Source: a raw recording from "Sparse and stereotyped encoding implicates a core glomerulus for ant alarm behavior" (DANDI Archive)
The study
The authors image odour-evoked calcium signals in the antennal lobe, the first smell centre of the brain, in living clonal raider ants (Ooceraea biroi), and ask how alarm pheromones are represented across its glomeruli and how alike this is between individuals. Ants received alarm pheromones, general odorants or paraffin oil (negative control).

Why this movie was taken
It is one of many recordings in the unilateral alarm pheromone set, not chosen for what it shows. A worker 92-99 days into adulthood expresses GCaMP6s in olfactory sensory neurons (ObirOrco-QF2, 15xQUAS-GCaMP6s; the line also carries ie1-DsRed); axon signal brightens as calcium rises. The pheromone 4-methyl-3-heptanone (12%) is given from 2.3 to 7.3 s. Two-photon imaging of the right lobe, 0.83 volumes per second, 40 frames, 0 to 47.18 s; up is lateral, right is anterior, though the picture may be rotated or mirrored. Left: fluorescence, dim planes brightened. Right: largest dF/F among planes against the first two volumes, black 0% or less to white +168%; falls are not shown. Both project 8 planes, 15 µm apart (35-140 µm deep), so depths overlap. Sideways shifts were corrected; bleaching and depth drift were not, and movement can cause speckle, patches or bright edges. Pixel 0.385 µm.

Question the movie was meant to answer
Does calcium signal in the lobe change around the pheromone pulse and, if so, where, when and for how long?

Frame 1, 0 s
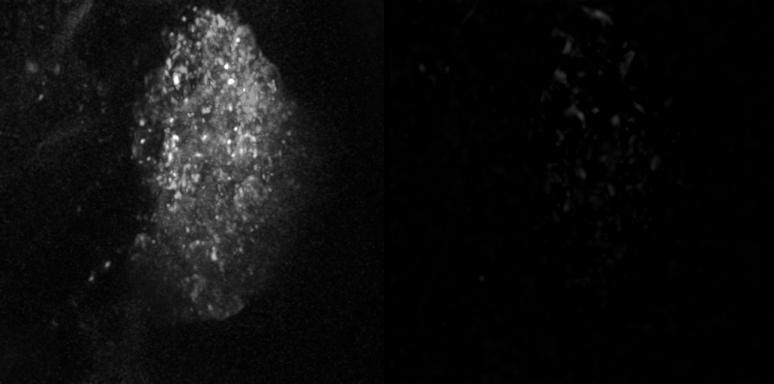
The right antennal lobe is at rest, before any pheromone has arrived. Olfactory sensory neurons in the antenna send their axons here. In insects generally, neurons that share a receptor converge on one glomerulus, where they synapse with projection neurons and local interneurons; clonal raider ants have about 500 glomeruli. GCaMP6s is expressed only in Orco-positive sensory neurons, so the signal reports presynaptic calcium in the axons rather than lobe output. When an odorant opens Or/Orco channels in the antenna, spikes travel to the terminals and voltage-gated calcium channels admit calcium. The pulse of 4-methyl-3-heptanone, starting at 2.3 s, will test whether this alarm signal recruits a few glomeruli or many.

For now, resting fluorescence fills an elongated neuropil packed with axon terminals, and its intense puncta are probably reporter-rich varicosities or aggregates, not evidence of firing. Glomerular borders are hard to separate because the depths overlap. The change map holds only faint, scattered flecks inside the lobe, with no glomerulus-sized patch active. Because this volume is half of its own baseline, those flecks mostly reflect differences between two volumes, through noise, slight movement or small spontaneous fluctuations, and they set the floor a real response must exceed.

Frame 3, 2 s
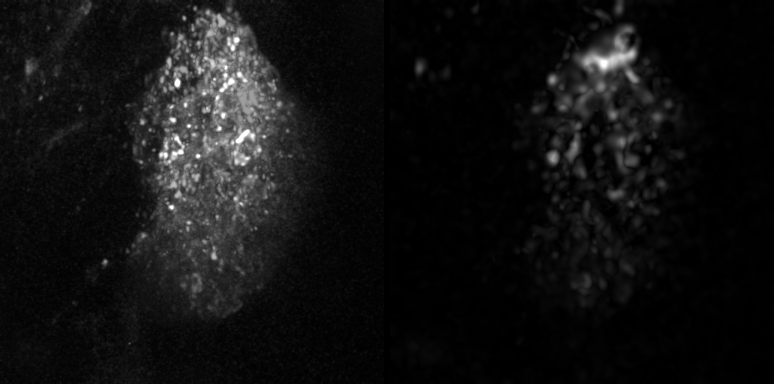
The lobe is moving in depth as the pheromone valve opens, so the curved band that brightens at its lateral end is probably displaced tissue rather than an odour response. The resting puncta rearrange in the same volume, with a ring-like cluster in the posterior mid-lobe fading while other puncta sharpen, and spots outside the lobe change too. Their pattern had already changed between the two baseline volumes, before any odour, so the movement need not be a reaction to it.

The timing also argues against 4-methyl-3-heptanone. This volume starts only about 0.1 s after the scheduled onset and takes about 1.2 s to scan, whereas odour must still travel to the antenna, open Or/Orco channels and send spikes to the terminals. In a similar preparation of this ant, calcium responses were typically not detected in the first five volumes (PMC11265976). The band lies at the lobe's edge, where a small shift brings new terminals into each plane. The weaker mottling elsewhere fits the same shift, and a fast terminal response is possible but not supported.

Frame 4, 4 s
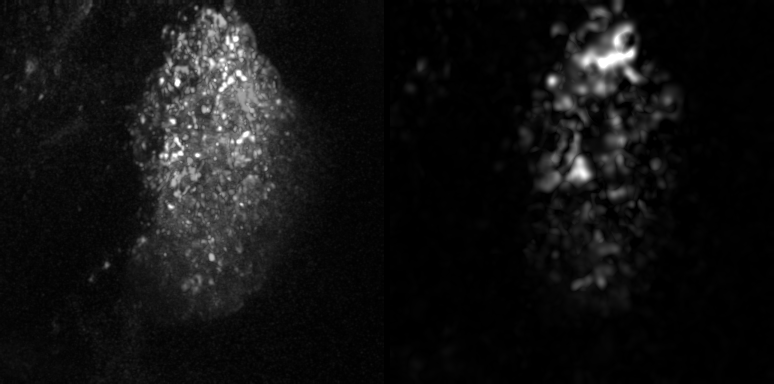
The lobe has probably moved further from its starting depth, carrying a different set of sensory terminals into the imaged planes. A compact, smooth-edged patch about 12 µm across, close to the size of a glomerulus, has appeared near mid-lobe on the posterior side, with a fainter rounded patch beside it, and the lateral band strengthens with them. The resting puncta depart further from their baseline arrangement in the same step, and small spots and narrow paired streaks elsewhere rise too.

Calcium entry in one receptor type's converging terminals could also light a discrete patch within one volume, so a fast response is not excluded. The pheromone has been on for barely more than a second, however, and the joint rise with edge structures favours displacement. Glomeruli differ in resting reporter content, so sliding a bright one into a plane that held a dim one would give a smooth, glomerulus-sized patch without any change in firing.

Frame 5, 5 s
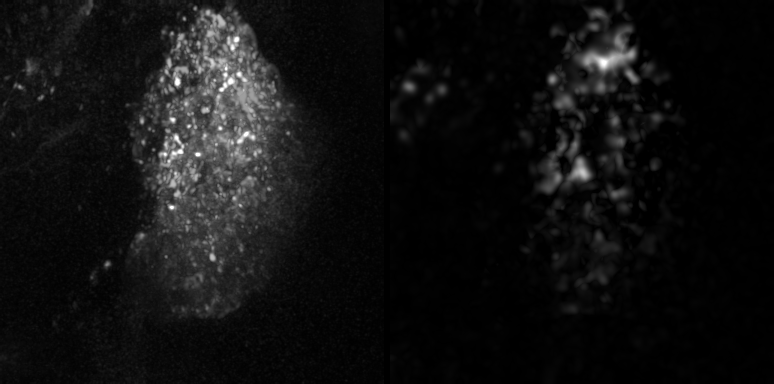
The lobe has probably swung part of the way back toward its starting depth, which dims the displaced structures although the pheromone is still on. The lateral band and the compact mid-lobe patch each lose about a third of their signal while keeping their places and shapes, and the fainter patch beside the mid-lobe one weakens slightly. The small edge spot and the paired streaks dim with them, and the resting puncta look more like baseline again. Puncta that appear outside the lobe on its posterior side also point to a change in depth.

Sensory adaptation could in principle lower calcium during a pulse; in Drosophila, GABA acting on sensory terminals contributes to adaptation to repeated odours (PMC3226658). Here, though, edge structures and glomerulus-sized patches fall together, which neither adaptation nor slow GCaMP6s decay predicts. The lobe still shows no broad recruitment, and its medial part stays near the mottled background.

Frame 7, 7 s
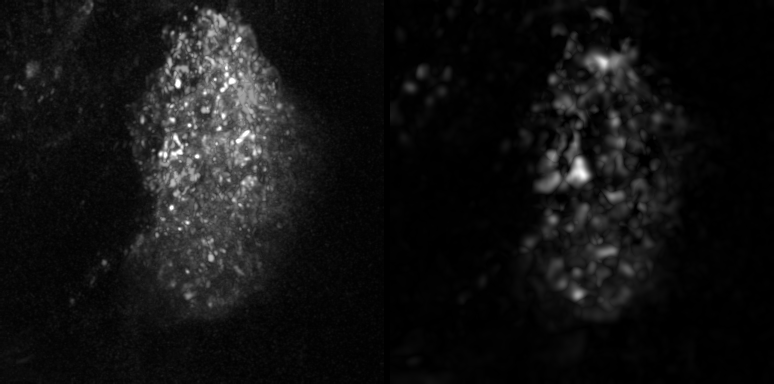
Calcium is probably beginning to rise in the terminals of one anterior mid-lobe glomerulus as the pheromone pulse ends. A faint arch has appeared there, and the underlying fluorescence brightens by more than a quarter over baseline while its immediate surroundings change far less. The lobe was already displaced in the preceding volumes without this signal, so depth alone does not explain it. A delay of nearly 5 s after the valve opens fits odour travel to the antenna followed by accumulating calcium; the same glomerulus brightens with a similar delay in this ant's other trials with the ketone.

The more conspicuous mid-lobe patch and its posterior neighbour recover to about their 4 s brightness. The lateral band rebounded first, then shrank to a compact core, with the edge spot and short streak following it. Weak patches now spread into the medial lobe, but its outline and resting puncta change in the same volume, so another depth shift explains them better than broad recruitment.

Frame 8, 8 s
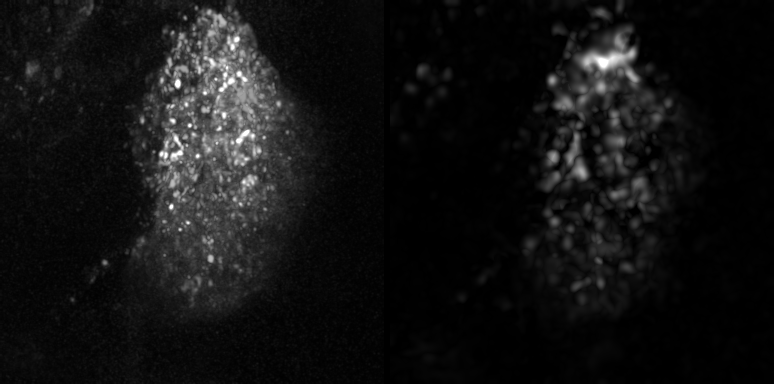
Calcium keeps rising in the anterior mid-lobe glomerulus about a second after the pulse ended. Its arch is now a distinct, thick-sided patch, and a cluster of puncta beneath it has grown brighter while the surrounding neuropil has hardly changed. Odour still lingering at the antenna could keep Or/Orco-driven spikes arriving, and GCaMP6s sums calcium over successive volumes, so a peak after valve closure is reasonable.

This rise does not follow the structures that move. The compact mid-lobe patch loses about half its signal and its posterior neighbour also dims, while the lateral band regrows into a broad, bright arc with the nearby streak and a ring-like edge patch. The medial patches fade and the resting puncta change again, so these opposite changes fit the lobe tilting or shifting in depth better than fresh sensory drive. Only the anterior glomerulus gains signal both in the change map and in brightness relative to its neighbours in two successive volumes.

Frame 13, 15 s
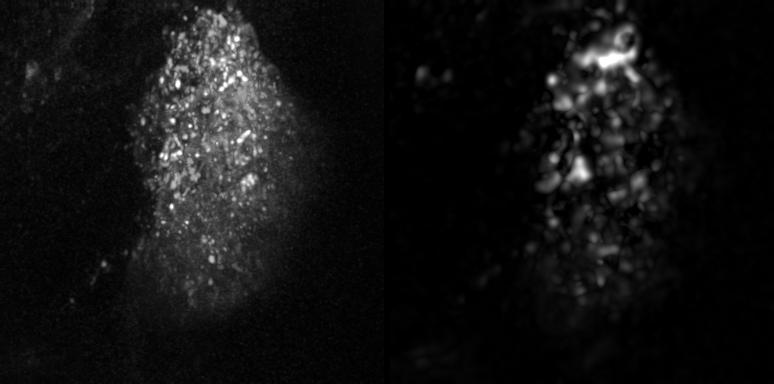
Calcium in the anterior mid-lobe glomerulus climbs to a plateau and stays there. By about 10 s its terminals shine roughly 50% above baseline, and they hold that level to about 15 s while the neuropil around them stays near baseline. No other part of the lobe brightens as strongly relative to its state during the pulse at a similar depth, so displacement is a poor explanation. Lingering odour probably prolongs Or/Orco-driven firing, with slow GCaMP6s decay adding to the persistence. In another recording with 12% ketone from this ant, the same glomerulus also peaks around 10 s.

The compact mid-lobe patch and its posterior neighbour are brighter in the map but less trustworthy. They rebounded to a maximum around 11 s, dipped, then partly recovered, alongside a lateral band and edge patch that stayed bright as a lastingly displaced edge could. Weaker patches persist elsewhere without progressive spread, so the convincing response is sparse.

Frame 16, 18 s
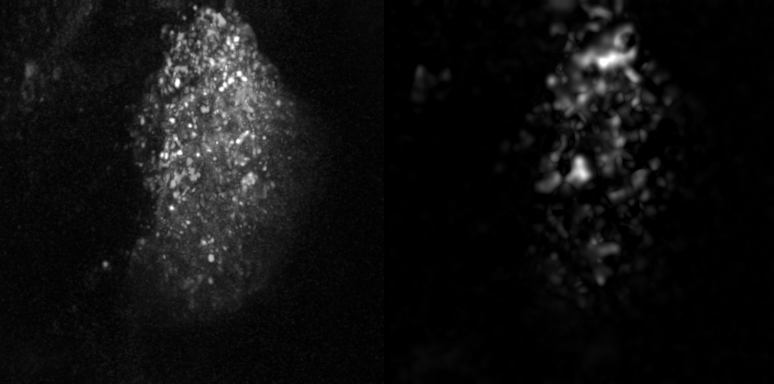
Calcium remains raised in the anterior mid-lobe glomerulus about ten seconds after the pheromone pulse. Its terminals hold close to their plateau until 17 s, then dim at 18 s while remaining brighter than their surroundings. Lingering odour, prolonged firing and slow indicator decay could all sustain the signal, and this recording cannot separate them. The drop at 18 s is too brief to call recovery, because resting puncta rearrange in the same interval.

The compact mid-lobe patch and its posterior neighbour show no clear decay either. The lateral band weakens at 17 s while the mid-lobe patch holds or brightens slightly, then the band partly recovers at 18 s as small patches appear beyond the lobe's lateral end. Different parts of a tilting lobe would not move equally, so this mismatch does not establish calcium in the mid-lobe pair. No further glomerulus-sized region joins the anterior one, and broad recruitment remains unsupported.

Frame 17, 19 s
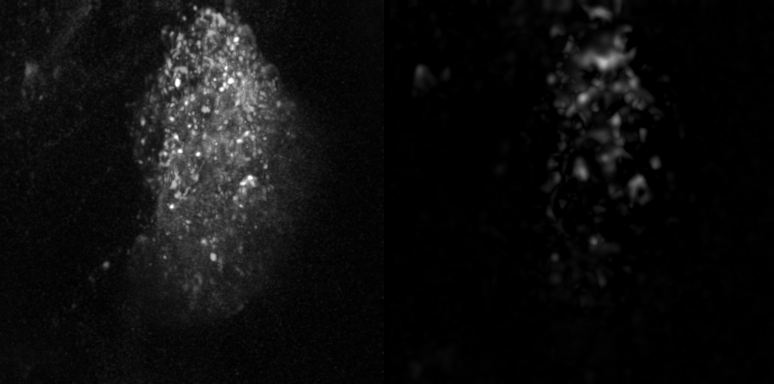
The anterior mid-lobe glomerulus now stands out as a hollow patch with terminal calcium still raised, about 12 s after the pulse. It brightens slightly while most other signal collapses, and the bright puncta beneath it are the same terminals that have outshone their surroundings since the end of the pulse. It is therefore not newly recruited; the loss of surrounding mottling makes it easier to see.

The lobe has probably shifted in depth again, back toward its starting position. The compact mid-lobe patch loses much of its signal within one volume and its posterior neighbour shrinks to a faint sliver, while the lateral band dims and its ring-like edge patch largely disappears. Resting puncta in the posterior mid-lobe change in the same volume, and thin curved lines appear along the lobe's posterior border, as a displaced edge would produce. This joint drop is faster than slow GCaMP6s should allow and weakens the case for calcium in the mid-lobe pair.

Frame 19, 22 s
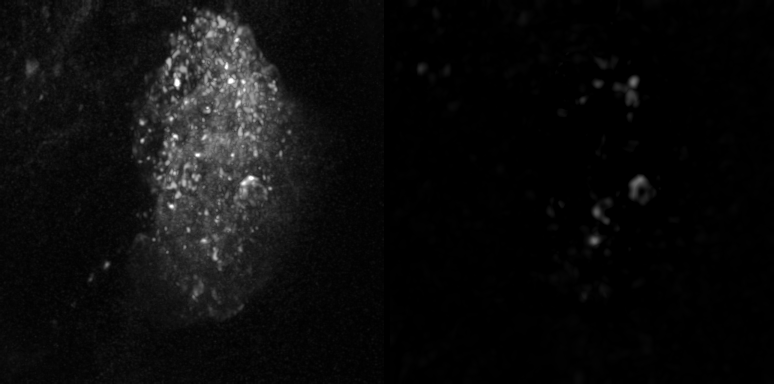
The lobe has returned close to its starting depth, and raised terminal calcium in the anterior glomerulus survives the return. The lateral band and the mid-lobe pair strengthen at 21 s, then almost vanish within one volume, too abruptly for calcium clearance reported by slow GCaMP6s. Movement explains most of that signal. The anterior patch instead forms a nearly complete ring about 9 µm across, and its fluorescence stands about 40% above baseline although the lobe as a whole has lost about 10%.

The ring matches a glomerulus that was only a dim, textured patch at rest, so its terminals have brightened at nearly the same depth. In honeybees, sensory axons branch mainly in a glomerulus's outer regions (PMC4148592), which would give such a shell. A C-shaped patch and a spot just medial to the ring also remain; these may be further terminals or small residual displacement. The ring began around the end of the pulse and has persisted, as a pheromone-driven response would.

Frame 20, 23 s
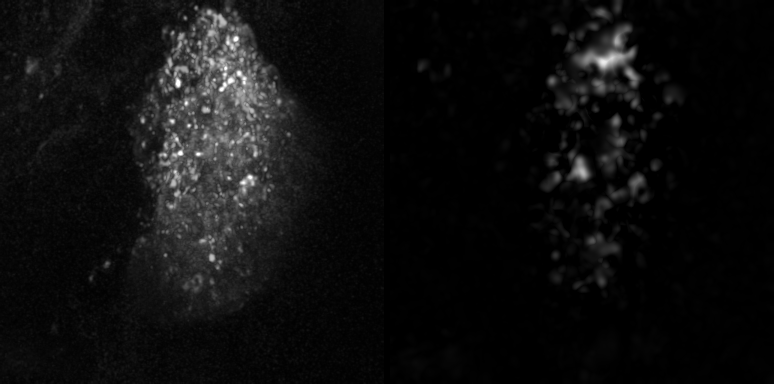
The lobe has probably moved back out of its starting depth, so its return at 22 s was only brief. The lateral band, the compact mid-lobe patch and its posterior neighbour all reappear within one volume, in the places they held before, about 16 s after the pulse. Fresh pheromone-driven spiking is unlikely so late, and the resting puncta and lobe outline change in the same volume. Brain movement, perhaps from muscle contraction or haemolymph pressure, could switch the planes between two sets of terminals and explain this off-and-on pattern. Mottling spreads widely with the shift and is not evidence of broad recruitment.

The anterior ring keeps its place and about nine-tenths of its brightness across the jump, which supports raised terminal calcium in that glomerulus. Its underlying fluorescence changes from a ring into clustered puncta, as at 10 to 15 s, so both depths cut through the same brightened terminals. The C-shaped patch and medial spot lose their distinct forms, which weakens them as responses.

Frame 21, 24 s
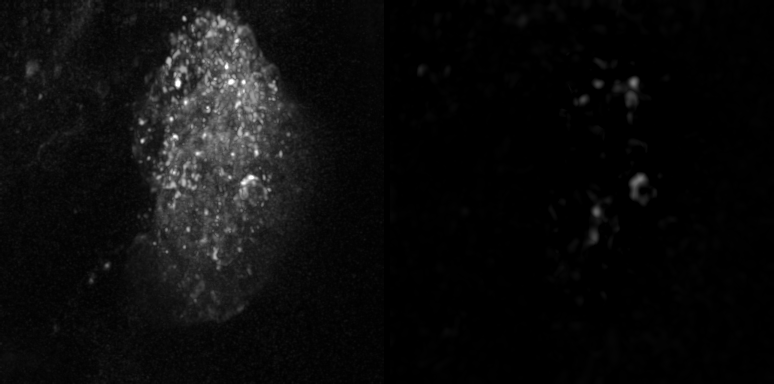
The lobe has probably swung back close to its starting depth, repeating the switch seen at 22 s. The lateral band, the compact mid-lobe patch and its posterior neighbour all vanish within one volume, far faster than slow GCaMP6s would report calcium clearance, while the resting puncta and lobe outline rearrange. This second disappearance strengthens the view that movement brings those structures in and out of the imaged planes.

The anterior ring again keeps its place and brightness, and its underlying fluorescence is once more a clear ring of puncta, about 45% above baseline. Terminal calcium in this glomerulus therefore remains raised about 17 s after the pulse. Lingering odour or continued firing could sustain it, as could slow clearance. Paired spots medial to the ring and small patches nearer the lateral end are also left, too fragmentary to call glomeruli. Broad recruitment remains unsupported.

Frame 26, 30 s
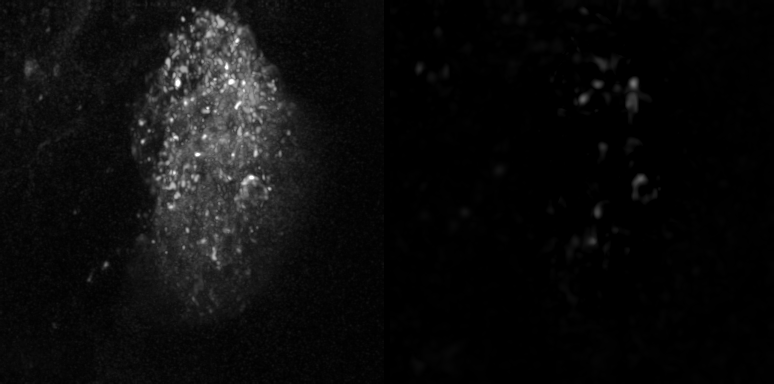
Calcium is falling in the anterior glomerulus's terminals. The ring fills out at 25 s, then dims over the next four volumes to an open C with about half the signal, while keeping its place over the ring of resting puncta. That gradual fall contrasts with the one-volume switches of the lateral band and mid-lobe pair, and it happens while the lobe remains near one depth. Slackening spikes and calcium clearance would produce it, ending a response that began around the close of the pulse and lasted close to 20 s near its plateau. The lobe's medial margin blurs gradually and the whole lobe dims by only about 2%, so slow depth drift may contribute but bleaching cannot account for the fall.

A V-shaped patch at the lateral end strengthens to 29 s, alongside wider mottling, then largely fades by 30 s. That shared timing, at the lobe's edge, favours movement over late recruitment. The small spots medial to it persist with little change, as lastingly displaced terminals might.

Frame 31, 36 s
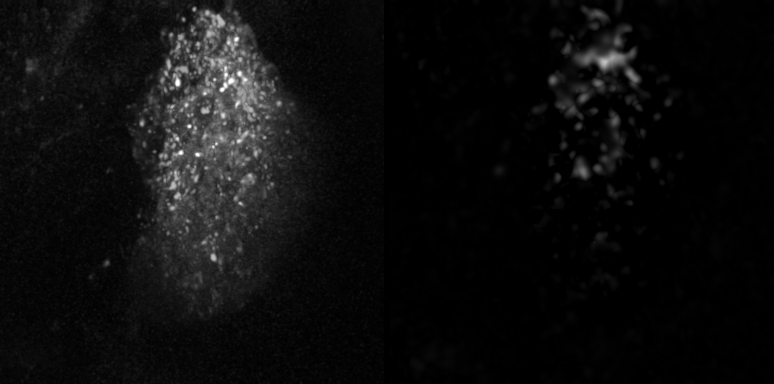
The lobe has probably resumed jumping between depths, so the abrupt widespread brightening is not good evidence for late recruitment. Patches across the lateral half and mid-lobe appear at 34 s, mostly collapse at 35 s and return more strongly at 36 s, while resting puncta switch arrangement in step. The compact mid-lobe patch and signal at the lateral end follow this pattern. Slow GCaMP6s decay could hardly permit such a collapse, and fresh pheromone drive is unlikely about 29 s after the pulse.

The anterior ring continues to lose calcium. It shrinks from a C to a short hook by 31 s, then to a small remnant by 35 s, near the starting depth where it was a full ring ten seconds earlier. At 36 s no ring stands out, although the same glomerulus was bright at a similarly displaced depth between 10 and 17 s. Its fade is therefore seen at both depths, which favours terminal clearance over loss of the structure from the planes. The lateral-end patch survives weakly at 35 s, where lasting displacement is at least as likely as calcium.

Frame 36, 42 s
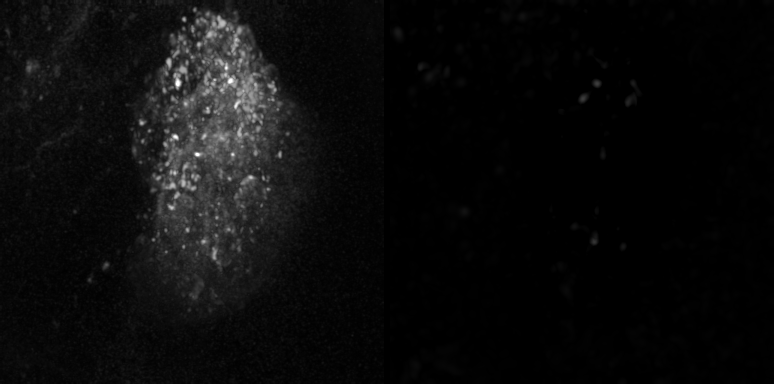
The anterior glomerulus's terminals have returned close to baseline calcium by about 35 s after the pulse ended. The lobe passes near its starting depth at 38 s and again at 42 s, and both times the ring of puncta is visible but carries almost no dF/F, unlike at 22 and 24 s. Bleaching hides part of the story at 38 s, when the ring is still about a fifth brighter than the lobe's overall loss of fluorescence would predict; by 42 s that excess is nearly gone. Clearance after spiking slackened fits this slow tail.

Between those two volumes the lateral band, the compact mid-lobe patch and its neighbour return together at 39 s, strengthen to 41 s and collapse by 42 s, as resting puncta switch in step. The climb probably reflects further displacement rather than late odour drive, and the anterior ring does not take part. The lateral-end patch, already weak at 38 s, is gone at 42 s, so sustained calcium there is unlikely. Only a few small spots remain.

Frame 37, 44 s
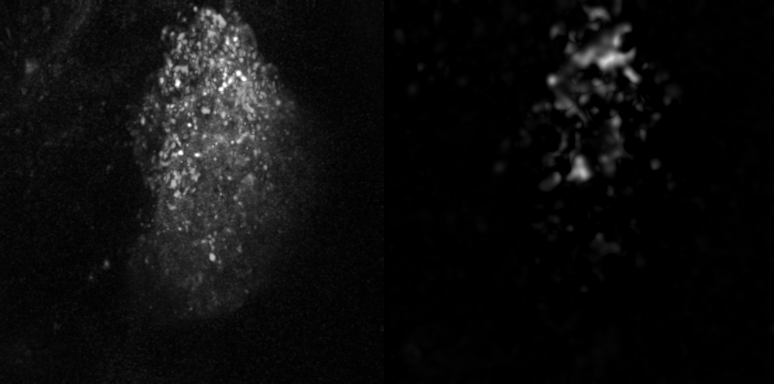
The lobe has probably jumped back to its displaced depth, so this brightening is unlikely to be a new response to the pheromone. Within about one volume the lateral band, the compact mid-lobe patch and its posterior neighbour return to their earlier places from near-darkness, together with fragmented mottling across the lateral half. The resting ring of puncta loses its form in the same step. Fresh Or/Orco-driven spiking some 36 s after the pulse would have to recruit all these terminals together, yet the same set has returned with each earlier jump. Brain movement, perhaps from muscle contraction or haemolymph pressure, explains that repetition more simply.

The anterior ring remains absent in dF/F, whereas at 23 s it survived a similar jump. Its missing signal at both depths modestly supports terminals that were active earlier and have since returned toward baseline calcium, although bleaching could contribute. The medial lobe stays mostly dark, so broad late recruitment remains unsupported.

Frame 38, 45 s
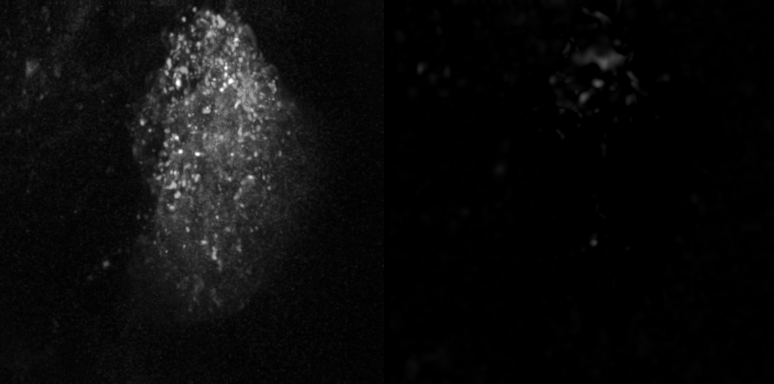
The lobe has probably swung back toward its starting depth, because nearly all the signal that appeared at 44 s collapses within one volume. The compact mid-lobe patch and its posterior neighbour vanish, as does most of the mottling across the lateral half, while the resting puncta rearrange and more become distinct in the medial lobe. Calcium clearance reported by slow GCaMP6s could hardly erase so many patches together at this speed, so the collapse supports movement over a late response.

The lateral band dims but remains as a faint, smooth patch with a few small spots just medial to it, whereas it vanished in the returns at 22 and 24 s. The lobe has perhaps returned incompletely or tilted, leaving its lateral end displaced; weak residual calcium in those terminals is possible but less likely. The anterior ring stays absent in dF/F, which fits terminals near baseline, and no other region resembles an active glomerulus about 38 s after the pulse.

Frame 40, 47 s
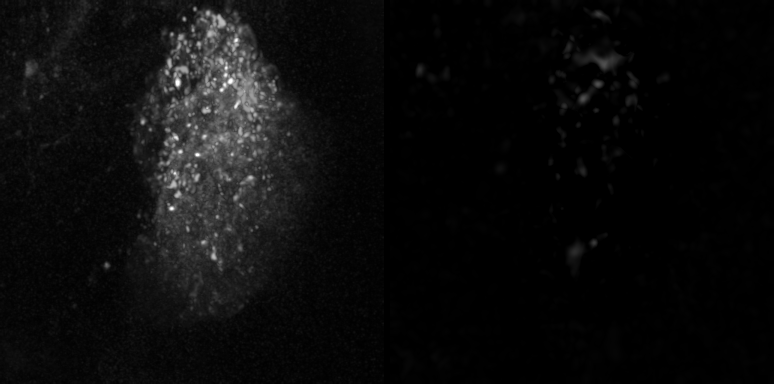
The lobe has probably made one more brief excursion in depth. The lateral band, the compact mid-lobe patch and mottling across the lateral half strengthen together at 46 s, then mostly collapse by 47 s. The band returns to nearly the shape and brightness it had at 45 s, which fits the lobe settling back at the same incompletely recovered position better than a new burst of terminal calcium about 39 s after the pulse. A weak, soft patch appears in the medial lobe beside a persistent spot, but the recording ends before its course can be judged.

Taken together, 4-methyl-3-heptanone was probably represented here by a sparse, slow response in one anterior mid-lobe glomerulus. Its terminals brightened around the end of the pulse, stayed bright until about 27 s and recovered over the next 10 to 15 s, at both depths. The lateral band and mid-lobe pair, although brighter in the change map, followed movement. A brief response hidden by the jumps elsewhere is still possible, and broad recruitment is not supported.

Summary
Olfactory sensory neurons carry odour information from the antenna to glomeruli in the lobe. Odorants open Or/Orco channels, spikes reach the axon terminals, calcium enters and GCaMP6s brightens. At rest (0 s) the lobe held reporter-rich puncta and little dF/F. One anterior mid-lobe glomerulus then gave the most convincing response. A faint arch appeared over it at 7 s, as the pheromone ended, and was distinct at 8 s. Its terminals reached about 50% above baseline by 10 s and stayed bright until about 27 s, forming a clear ring at 22 and 24 s. The ring fell to about half by 30 s, left a remnant at 35 s and was near baseline by 42 s. The larger signals behaved differently. A lateral band (from 2 s), a compact mid-lobe patch and its posterior neighbour (from 4 s) nearly vanished within one volume at 22 and 24 s, then later returned together repeatedly (23, 36, 39 to 41, 44 and 46 s) as resting puncta switched arrangement. Brain movement in depth explains most of that signal.

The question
Yes, probably in one place. The anterior glomerulus rises about 5 to 6 s after the valve opens, peaks around 10 to 13 s, holds to about 27 s and recovers by roughly 36 to 42 s. Movement is a poor explanation: the lobe was already displaced at 4 to 6 s without this signal, the ring survived jumps in both directions at 22 to 24 s, and it was absent at both depths late on. In this ant's other 12% and 48% trials the same glomerulus also brightens from about 5 to 7 s, and more lastingly at 48%. Such sparse coding matches other work, where few of the roughly 500 glomeruli responded to this ketone (PMC11265976). No paraffin-oil trial was compared, so odour specificity is not shown here. The band and mid-lobe pair precede the expected odour response and follow depth, although a small early response beneath them is not excluded. No frame convincingly shows broad recruitment; the widespread mottling at 7 s came with a depth shift.

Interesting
1. The response outlasts the 5 s pulse by about 20 s before it falls. Odour lingering at the antenna, prolonged sensory firing or slow calcium clearance could sustain it. Confidence is high for the long duration and low for its cause. Test: measure odour concentration at the antenna and record sensory spikes during the same pulse, with paraffin oil as the control.

2. The responding glomerulus has a hollow centre in both fluorescence and dF/F at 22 s. Sensory terminals may occupy its outer shell, as in honeybees (PMC4148592). Confidence is moderate. Test: stain synapses, sensory axons and projection neurons together.

3. The lobe alternates between roughly two depths. Its puncta already changed between the first two volumes, before the pheromone, so the movement need not be an alarm reaction; muscle contraction or haemolymph pumping could drive it. Confidence is fairly high for movement and low for its cause. Test: film the body during pheromone, paraffin-oil and no-flow trials, with a calcium-insensitive fluorophore in the same axons.

